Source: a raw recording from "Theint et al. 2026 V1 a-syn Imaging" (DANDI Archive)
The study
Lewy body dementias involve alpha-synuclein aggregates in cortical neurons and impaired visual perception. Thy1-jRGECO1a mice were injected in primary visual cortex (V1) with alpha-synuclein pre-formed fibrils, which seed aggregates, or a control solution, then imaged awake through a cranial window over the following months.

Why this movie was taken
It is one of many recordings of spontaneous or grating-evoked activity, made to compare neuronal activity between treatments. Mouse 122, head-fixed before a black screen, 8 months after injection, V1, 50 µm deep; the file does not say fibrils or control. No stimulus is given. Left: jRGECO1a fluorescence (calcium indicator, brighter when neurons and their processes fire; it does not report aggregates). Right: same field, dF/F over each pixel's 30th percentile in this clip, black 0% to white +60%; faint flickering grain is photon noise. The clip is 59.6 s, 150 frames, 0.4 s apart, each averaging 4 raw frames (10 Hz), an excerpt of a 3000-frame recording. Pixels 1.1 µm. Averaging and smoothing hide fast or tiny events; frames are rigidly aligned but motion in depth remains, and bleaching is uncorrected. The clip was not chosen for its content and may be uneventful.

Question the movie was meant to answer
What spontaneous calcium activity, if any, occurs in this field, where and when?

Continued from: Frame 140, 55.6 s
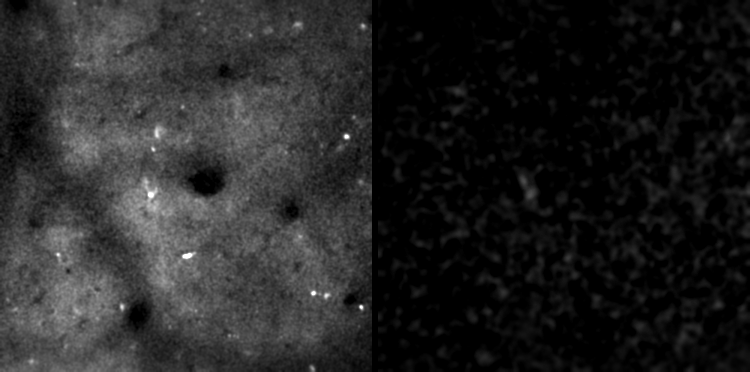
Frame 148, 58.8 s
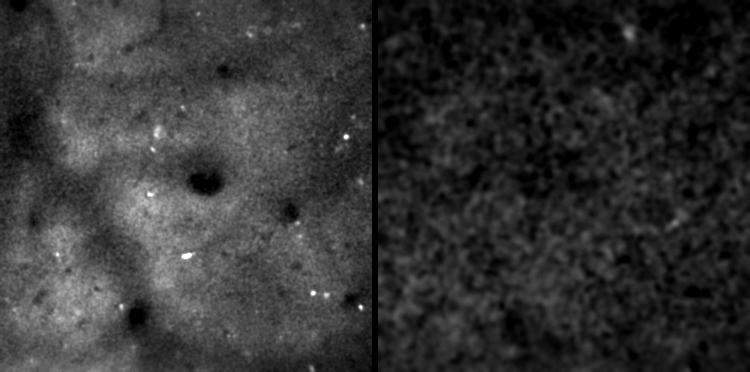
The ring-shaped cell beside the steady punctum fires again while the layer 1 neuropil around it is low. It lifts to about 40% above its surroundings at 57.2 s, nearly half at 57.6 s, and has lost most of that by 58.0 s, before the neuropil has recovered. A 0.4 s step spans two to four half-decays of jRGECO1a in these mice, so this abrupt end is what clearance after the last spikes predicts. The ring's outline around its dark centre is the same as in earlier episodes, and neighbouring puncta keep theirs, which favours calcium over refocusing. Its timing is independent of the neuropil: it has lit in lulls, before rises and after them.

The neuropil sits 2-3% below reference from 56.8 to 57.6 s, is back about 4% above field-wide by 58.4 s, and strengthens below the central vessel by 58.8 s, a modest return of shared input. The wedge loses its signal by 56.8 s and shrinks to its core, staying quiet as that input returns. A streak at the smaller vessel's rim reappears, where a small wall shift could mimic activity. A compact spot in the row near the edge persists at 58.4 and 58.8 s, and brief firing there is possible but unproven.

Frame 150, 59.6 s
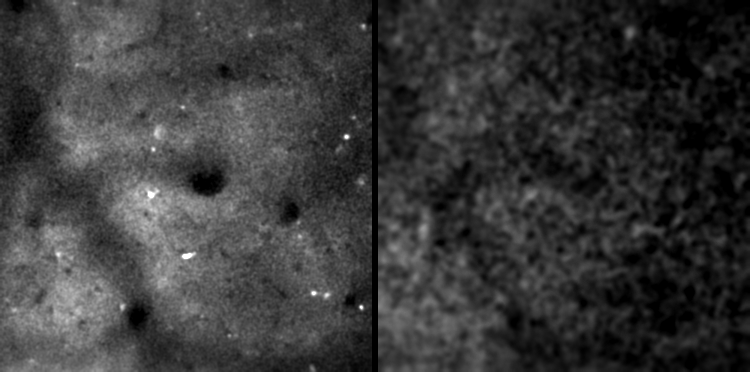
The layer 1 neuropil ends the clip with another strong shared rise that becomes lopsided, as input reaching some axons and tufts longer than others would make it. Diffuse signal is about 12% above reference at 59.2 s, highest on and across the large vessel shadow. By 59.6 s it persists there at about 15% and has fallen to about 5% on the far side, beyond the smaller vessel. The steady puncta do not brighten with it, so a return to focus is an unlikely main cause, though tilt could add to the asymmetry. The wedge regrows slightly yet barely stands out in dF/F. The spot in the row near the edge persists faintly, and a small elongated spot across the vessel shadow appears only in the last frame, too briefly to interpret.

Over the minute, the ring-shaped cell gives the best evidence of local spontaneous firing, followed by the body near the smaller vessel, the wedge and the arc-shaped body across the shadow. All look like small somata. The field-wide swings are probably shared neuropil activity, with a minor, unmeasured contribution from movement.

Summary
In layer 1 of V1, apical tufts of deeper pyramidal neurons mesh with local and long-range axons. Firing or strong input admits calcium, which brightens jRGECO1a; extrusion and unbinding then dim it, with a half-decay of 110-180 ms in V1 somata of Thy1-jRGECO1a mice [PMC6181368]. The neuropil rose and fell together all minute, with highs of 8-12% at 7.2, 10.4, 25.2, 53.6 and 59.2 s and lulls of 8-18% at 6.0, 16.0, 22.0, 28.4 and 52.4 s. Steady puncta, which ignore calcium, kept their brightness and width through these swings, so shared neuropil activity is likelier than movement in depth.

Small cell-like bodies also lit up on their own. A ring around a dark centre, with a short process, brightened by 25-50% at 8.0, 20.0, 23.6-24.4, 28.8-29.2, 33.2, 44.8, 46.8-48.4 and 57.2-57.6 s, out of step with the neuropil. A body near the smaller vessel lit at 25.2-25.6 s, an arc-shaped body across the vessel shadow at 45.6-46.0 and 54.0-54.8 s, and a wedge near the central vessel at 9.2-12.0, 37.2-38.4, 39.6, 42.4-42.8 and 55.2 s.

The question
The field shows probable spontaneous activity of two kinds. One is shared: the layer 1 neuropil fluctuates across the whole field over fractions of a second to about two seconds, including pauses deeper than its rises are high. The other is local: a few bodies that look like small somata fire briefly and mostly independently. The ring is the strongest case, then the body at 25.2 s; the wedge and arc are probable. Active somata elsewhere in this study's recordings have the same ring shape and fade over similar times, but here they are few. Calcium was not checked against electrical recording or a calcium-insensitive label, so firing is inferred. Small depth shifts may still shape some signals, especially at vessel rims. Silence of fine processes cannot be inferred, nor can any effect of fibrils.

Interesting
1. The ring brightened in at least eight episodes at irregular intervals. It is probably one small layer 1 neuron with its nucleus excluding the indicator, a cell type that Thy1 would label only sparsely; a process wrapped around an unlabelled cell is the alternative. Moderate confidence. A z-stack, GABA staining and fast imaging of several planes would decide.

2. At 52.4 s the neuropil lost about 18% in every part of the field while the steady puncta lost nothing. That is hard to explain by focus, excitation or blood absorption, and suggests that tonic spontaneous input paused. Moderate confidence; pupil, locomotion and field-potential recording would show whether it follows arousal.

3. The wedge's outer body and prongs brighten around a core that is always bright (9.2-10.4 and 42.4 s). It may be a small neuron carrying lysosome-stored indicator, partly driven by the shared input. Moderate to low confidence, since its shape also varies; LAMP-1 staining and a calcium-insensitive fluorophore would test it. A soft patch beyond the smaller vessel also recurs (6.4-6.8, 37.6 and 50.8 s) and may be a group of processes recruited together.

